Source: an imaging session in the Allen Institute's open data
# A seesaw between layer 1 and a few deeper interneurons in visual cortex

Most of the inhibitory neurons in this patch of mouse visual cortex rose and fell together. About one in twenty-five did not. These few cells lay scattered among ordinary neighbours deeper in the cortex. They tended to fall when the layer 1 cells rose, and to rise when layer 1 fell. They kept that role for a whole hour, while the mouse changed from sitting and licking for water to sprinting and rarely earning any.

The same population held a second surprise. The mouse was looking at motionless stripes, which might be expected to fade from cortical activity within seconds. The interneurons still reported them after more than a minute. When the stripes were horizontal, many cells seemed more sensitive to where they fell than to which way they ran.

## The circuit and the hour

Cortical interneurons divide their work. Parvalbumin cells inhibit the cell bodies of pyramidal neurons. Somatostatin cells and many interneurons of layer 1 inhibit their dendrites, where feedback from other areas arrives. Cells expressing vasoactive intestinal peptide (VIP) mainly inhibit other interneurons. In this male mouse, 109 days old, the calcium indicator jGCaMP8s was targeted to inhibitory neurons as a whole. The classes were therefore recorded together but cannot be told apart, and every class name attached to a result below is an inference.

Two-photon imaging followed 554 cell bodies in primary visual cortex, in eight planes 400 µm wide and 38 to 308 µm deep, about eleven times a second. Cells that seemed to appear in two planes were counted once. "Layer 1" here means the 58 cells of the top plane, though the next, at 76 µm, may also lie in that layer. Activity is given as fractional change in fluorescence (ΔF/F) or in units of each cell's own standard deviation (SD).

The mouse was at an early stage of learning to detect visual changes (Groblewski et al., 2020). A static grating filled the screen and now and then switched between vertical and horizontal. A lick within a second earned water, and a premature lick postponed the switch. Each orientation came in two versions, here called A and B, which by the published protocol differ in the placing of the black and white stripes. There were 184 changes.

The hour fell into two parts with a short transition between them. In the first 31 minutes, the sitting period, the mouse averaged 2 cm/s and licked after all 48 changes. It also licked every few seconds regardless, which kept single gratings on the screen for up to 142 s. It was nonetheless using its eyes: 74% of first licks came 0.3 to 0.65 s after the change, against 24% expected from its licking rhythm. In the last 23 minutes, the running period, it averaged 25 cm/s and earned water on only 3 of 102 chances.

## Missed changes still drive the interneurons

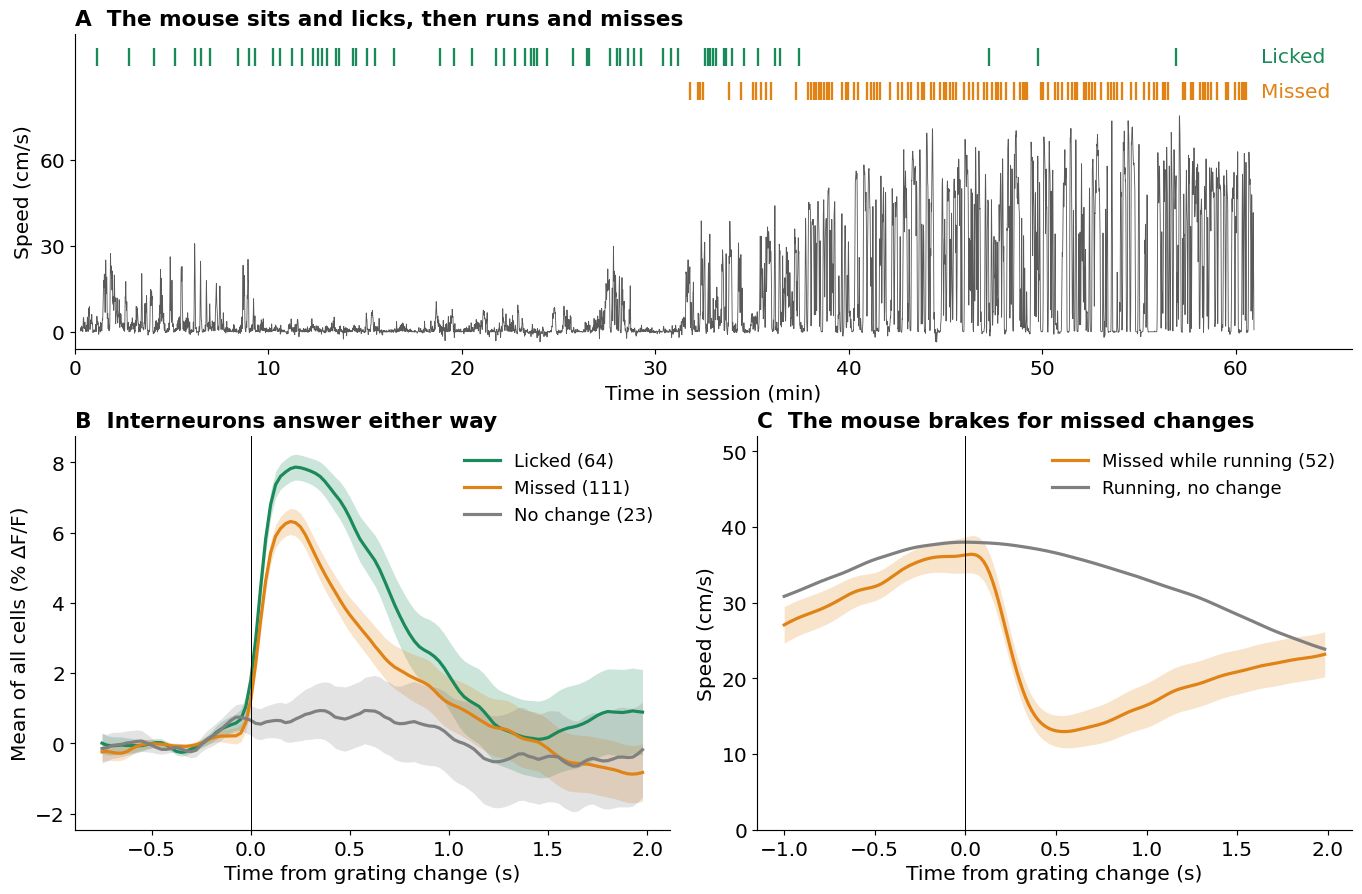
A change of grating excited 77% of the cells within 0.35 s and suppressed 4%. The population signal rose within one imaging frame, peaked at 0.2 s and had halved by 0.7 s (panel B). Between 81% and 91% of cells responded in each plane from 152 µm down, but only 45% did so in layer 1. Such a fast, widespread volley is what one expects from interneurons that pool many excitatory inputs.

The volley survived the collapse of performance. It averaged 7.2% ΔF/F when the mouse licked and 5.6% when it missed. The pattern across cells on misses closely matched that of the sitting period (correlation 0.89). Misses came late in the hour, so the difference in size cannot be separated from the passage of time.

The mouse's legs showed that it still saw the changes (panel C). On 52 misses that began during running, it slowed from 35 to 14 cm/s. It at least halved its speed on 71% of them, against 17% of comparable moments without a change. Most of these misses were therefore failures to lick, perhaps from fading thirst, and not failures of vision.

## A small minority opposes layer 1

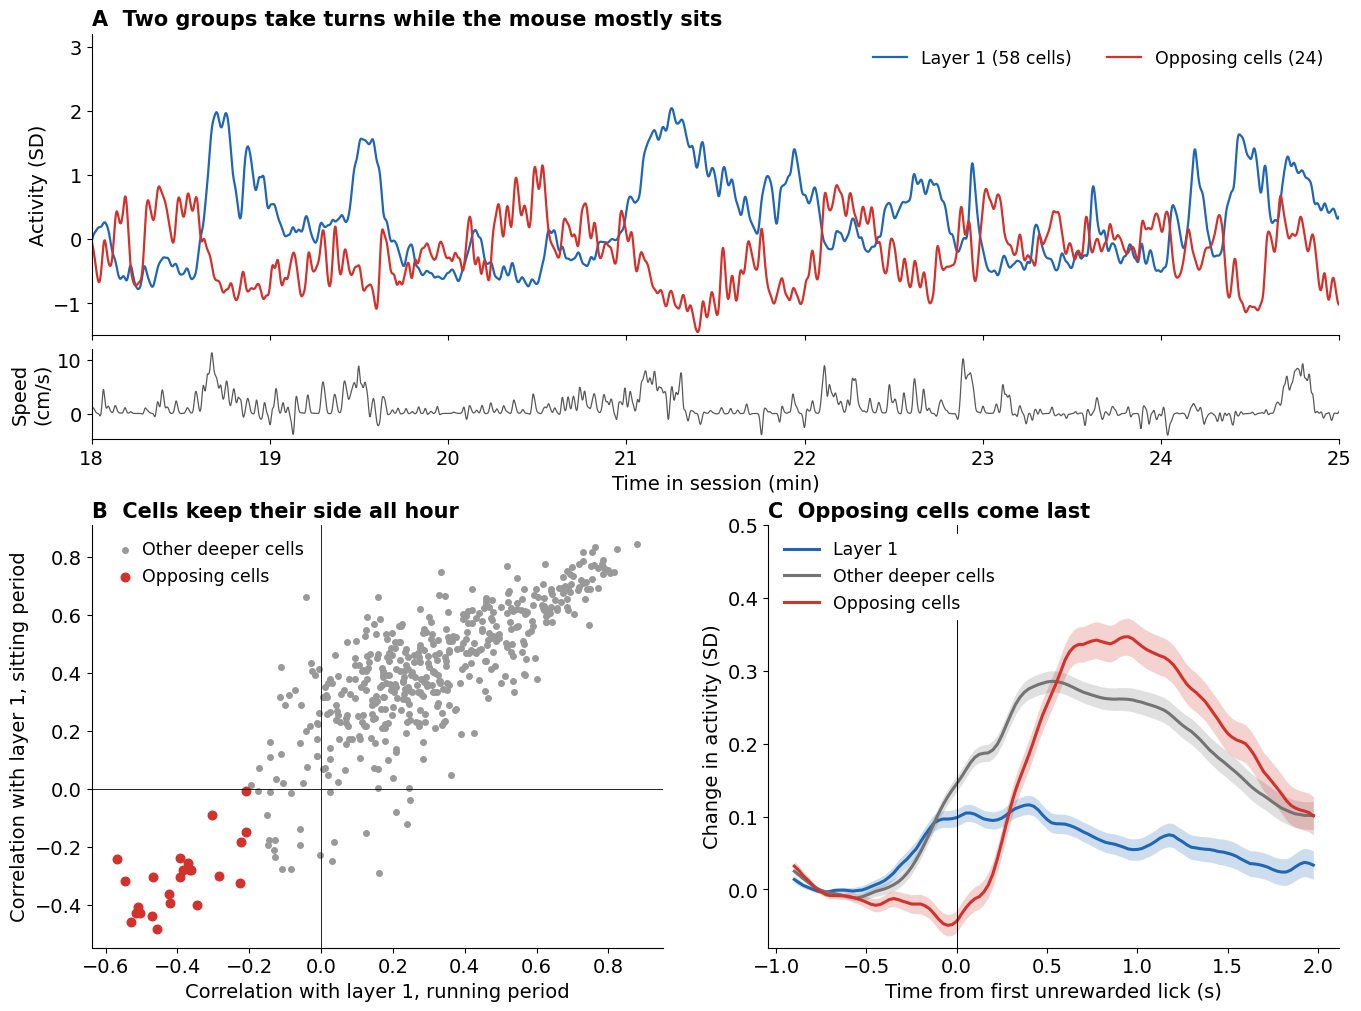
Apart from their responses to the gratings, the interneurons shared a great deal of activity. In the sitting period 88% of pairs were positively correlated, and a single common fluctuation carried 31% of the variance. Wheel movement and licking accounted for about half the variance of the population average. Sideways distance hardly mattered. The mean correlation was 0.26 for cells within 50 µm of each other across the cortex and 0.23 for cells more than 300 µm apart.

Twenty-four cells, 4% of the population, moved against layer 1. I call them the opposing cells. They were picked out in the running period by a correlation with layer 1 below −0.2, with slow drift removed, which leaves the sitting period as an independent test. There, all 24 were again negatively correlated with layer 1, a few only barely, compared with 22 of the 472 other deeper cells (panel B). The two group averages had a correlation of −0.50, whereas traces shifted in time never went beyond −0.13. Layer 1 rose in swells lasting many seconds, often while the mouse shuffled its feet, and the opposing cells sank beneath each large swell (panel A). They opposed only the shallow cells: their correlation was −0.2 with the planes at 76 and 118 µm, but +0.2 with the deepest three.

The opposing cells appeared in every plane from 76 to 308 µm, half of them in the deepest two. They did not cluster in space. A typical one had a correlation of −0.31 with layer 1, while its nearest ordinary neighbour, 25 µm away, had +0.37. Yet they were as tightly correlated with one another (0.36) as the layer 1 cells were. Their boundary is somewhat arbitrary, and the rest of the population formed gradients more than stable, separate groups.

Movement did not create the opposition. It was unchanged when the wheel was nearly still, and it strengthened to −0.68 when the effects of running and licking were removed. Its size does depend on subtracting the glow of the surrounding axons and dendrites, the neuropil, which followed layer 1 closely (+0.91). Without that correction the group correlation was about zero, or −0.35 with behaviour removed. Even so, about half of the 24 cells stayed negative in their raw signals, against a background pulling them the other way.

A known connection could produce this. In auditory cortex, somatostatin cells strongly inhibit layer 1 interneurons and receive weaker inhibition in return (Abs et al., 2018). My best guess is that the opposing cells are a subset of somatostatin cells. If so, the seesaw would pass control of pyramidal dendrites back and forth between two sources of inhibition. Shallow VIP cells, if they rise with layer 1, could also push the opposing cells down, as could a common input with opposite effects. Interneuron subtypes in visual cortex differ in their relation to arousal and in their acetylcholine receptors (Bugeon et al., 2022). Neither group consistently led the slow swings, and this recording cannot choose among these accounts.

## The opposing cells are recruited late

The sitting mouse's habit of licking in vain gave 369 separate bouts with no reward and no change on the screen. These excited 84% of the interneurons. The mean rise peaked at 4.4% ΔF/F, about two-thirds of the peak response to a real change of grating. Each bout came with a small jerk of the wheel, so this is a response to the whole action and not specifically to the tongue.

The groups joined in order (panel C above). Layer 1 and the majority began to rise roughly 0.3 s before the tongue touched the spout, and the majority was halfway to its peak at the moment of contact. The opposing cells reached their halfway point 0.38 s after contact (95% interval 0.34 to 0.42 s). About a third of them first dipped. Without neuropil correction the group showed no dip, but still lagged by about a quarter of a second.

They were also slower for vision. A change of grating excited 21 of the 24, on average more than twice as strongly as the other deeper cells, but they reached half their peak about 50 ms later. That difference is smaller than an imaging frame and roughly halves without neuropil correction. Both groups can thus rise together for a brief event, and their opposition belongs to slower fluctuations.

Lateness played no part in choosing these cells, but it was not theirs alone: some 35 other deeper cells followed licks at least as late. It suits somatostatin cells, whose excitatory inputs are known to start weak and strengthen during repeated firing. Slower calcium handling could also contribute. The early rise of the majority probably reflects a motor or arousal signal that precedes the lick.

## Sprinting divides shallow cells from deep ones

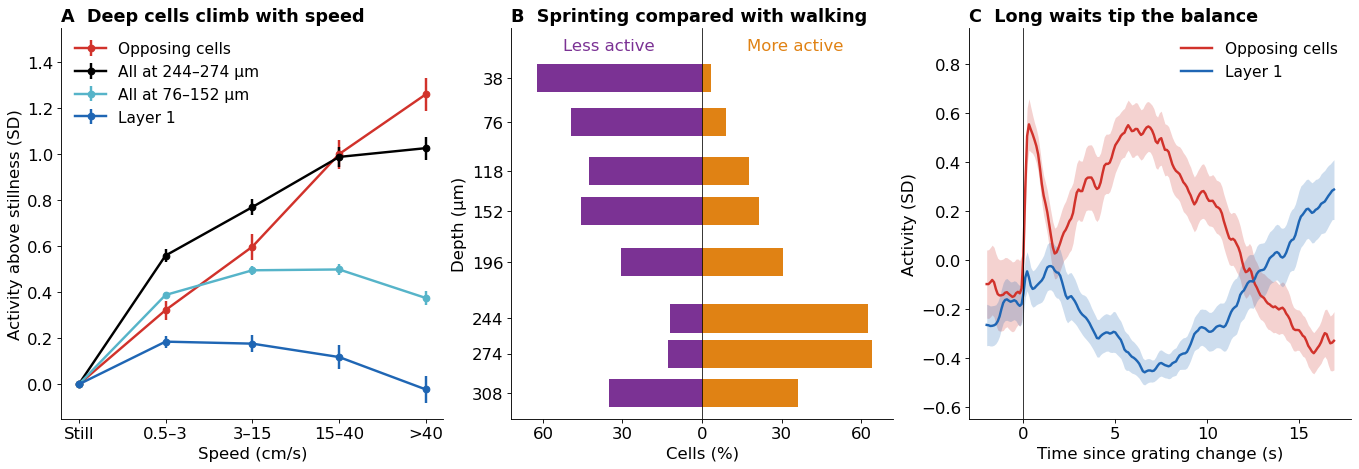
Locomotion is known to excite several interneuron classes in visual cortex (Pakan et al., 2016), and 80% of these cells were more active during walking than at rest. Little movement was needed. In the running period, fidgets of under 3 cm/s, which include the edges of runs, raised the average cell by 0.41 SD, and sprints of over 40 cm/s raised it by only 0.55 SD. In the sitting period, when fast movement was rare, the rise was more graded, from 0.31 SD for fidgets to 0.86 SD for the fastest movement.

The flat average of the running period concealed a split by depth (panels A and B). Between walking, at 3 to 15 cm/s, and sprinting, 62% of layer 1 cells lost activity and 3% gained. At 244 to 274 µm the proportions were nearly reversed: 63% gained and 12% lost. The deepest plane broke the trend, with gains and losses about equal. Each cell's tendency repeated closely in alternate stretches of the recording (correlation 0.93).

The opposing cells followed speed steeply, and 23 of the 24 gained from walking to sprinting. Layer 1, on average, was no more active in a sprint than at rest. That is unexpected, because its main cell types are counted among those most excited in alert states (Bugeon et al., 2022).

The grating may be the reason. Locomotion boosts somatostatin cells when a large stimulus is present (Dipoppa et al., 2018), and here a full-screen pattern was always present. A plausible account is that modest movement excites nearly every interneuron, while fast running drives dendrite-targeting cells hard enough to push layer 1 back down. Parvalbumin cells may add to the split, since the same study found shallow ones suppressed by running and deeper ones excited. Displacement of the brain during sprints cannot be wholly excluded. It would not easily explain the next result, in which the same cells reversed even during unbroken running.

## Long waits tip the balance back

In the running period a grating typically lasted 10 s, but 26 stayed for more than 17 s. These waits were mostly the mouse's own doing: while running fast it tripped the lick sensor, perhaps without true licks, and so postponed the change. During them the two groups slowly exchanged places (panel C above). The opposing cells peaked about 6 s after the change, close to the lowest point of layer 1. The two then reversed direction and crossed at about 13 s.

The mouse slowed from about 40 to 25 cm/s over the same interval, but that explains only part of the exchange. In 21 waits it ran faster than 30 cm/s both early (3 to 9 s) and late (beyond 13 s), usually with a pause between. Between those fast stretches layer 1 rose by 0.66 SD, rising in 18 of the 21 waits. The opposing cells fell by 0.77 SD, falling in 17. Both shifts were present without neuropil correction, and in seven of eight waits with unbroken running. Allowing for speed and recent running left about 0.4 SD in each group. The suppression of layer 1 during sprints was thus temporary.

It is tempting to read this climb as expectation of an overdue change. Against that, layer 1 showed no such climb over the same interval in the sitting period, when the mouse was actually working for water. A simpler guess is that the opposing cells adapt during sustained strong drive and so release layer 1. Arousal that builds over a long run is another candidate, and no pupil measurement was available to test it.

## A motionless grating stays in the population for over a minute

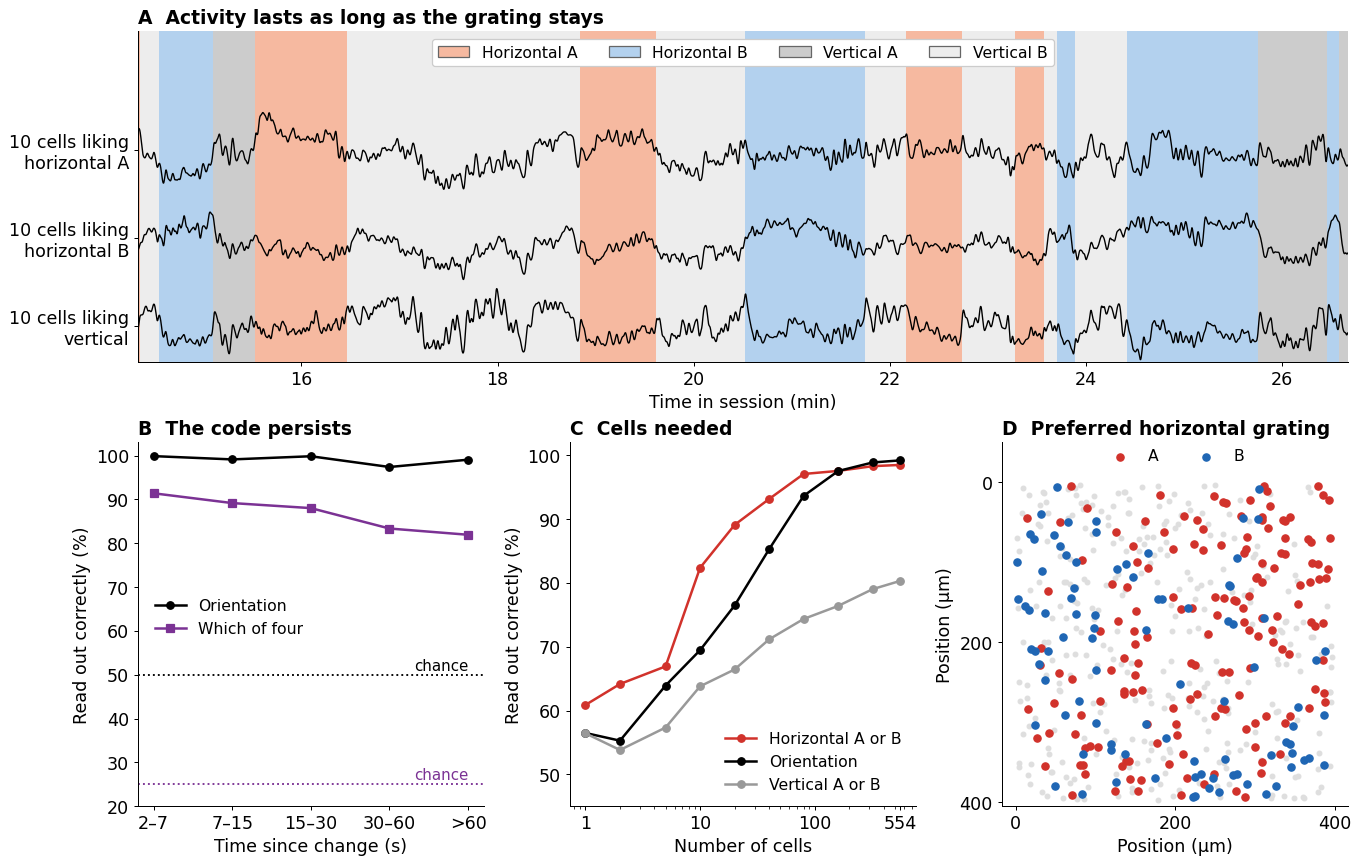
After the opening volley, each grating left its own lasting pattern, with some cells raised and others lowered. Panel A shows strongly selective cells, chosen in the running period and displayed in the sitting period. Their preferences ride on top of the shared fluctuations.

One second of population activity identified the orientation on the screen 99% of the time, in stretches of the recording that the readout had not been trained on. A readout built from the first 2 to 7 s of each grating was still 99% correct beyond 60 s, on the ten gratings that lasted so long (panel B). The orientation pattern had not even shrunk. Identification of the exact grating out of four declined from 91% to 82%, where shuffled labels gave 25%. Telling horizontal A from B fell from near perfect to about 70%, on just four long showings. The code survived the change in behaviour: a four-way readout learned from the sitting mouse was 87% correct in the running mouse.

The information was spread thinly (panel C). Twenty random cells gave the orientation 77% of the time, and 80 cells gave it 94% of the time. The animal's own movement was easier to read, since 20 cells told running from near-stillness with 90% accuracy.

These inhibitory cells therefore stay specific to a scene long after the scene has stopped changing. The probable source is continuing input from the thalamus and local excitatory cells. Small eye movements, not measured here, may keep refreshing that input, although orientation remained 98% readable when the wheel was still.

## Stripe position can matter more than orientation

The two horizontal gratings had the same orientation, yet 46% of cells distinguished them 3 to 6.5 s after a change. Only 34% distinguished horizontal from vertical. The population patterns for the two horizontal gratings differed by 0.43 SD per cell, more than either differed from a vertical grating (0.30 to 0.37 SD). Twenty cells told them apart 89% of the time.

The two vertical gratings were much harder to separate. Only 19% of cells did so, and the whole population reached just 80% accuracy.

Preference had a weak spatial order (panel D). In the quarter of the population at one side of the field, 63 selective cells preferred horizontal A and 16 preferred B. In the opposite quarter the count was 28 to 30. The gradient was stronger than in any of 2,000 shuffles, and the neuropil showed a gradient in all eight planes. Orientation preference had no comparable order.

The mouse itself treated the two horizontal gratings differently. In the running period it averaged 34 cm/s during B and 16 cm/s during A, for reasons unknown. That does not account for the neural difference, which was about as large in the sitting period.

The likely mechanism is the map of visual space. A patch of cortex this small views a small part of the screen, and swapping broad stripes changes whether that part is light or dark, or which way an edge faces. An interneuron that pools its neighbours would blur their varied orientation preferences but keep their shared position. Mice move their eyes mostly sideways, which would shift vertical stripes across the retina and leave horizontal ones in place. That could explain the asymmetry, as could the chance position of this patch relative to the stripes.

## What one session can support

These are correlations from one hour in one mouse, in which motivation, running and elapsed time changed together. They show two things coexisting in the inhibitory population: a steady description of the screen, and a slowly shifting balance between layer 1 and a small deeper group. The proposed circuit makes a testable prediction. Molecular labelling should show the late-responding opposing cells to be somatostatin cells, and silencing them should abolish the dip in layer 1 during the first seconds of a sprint.

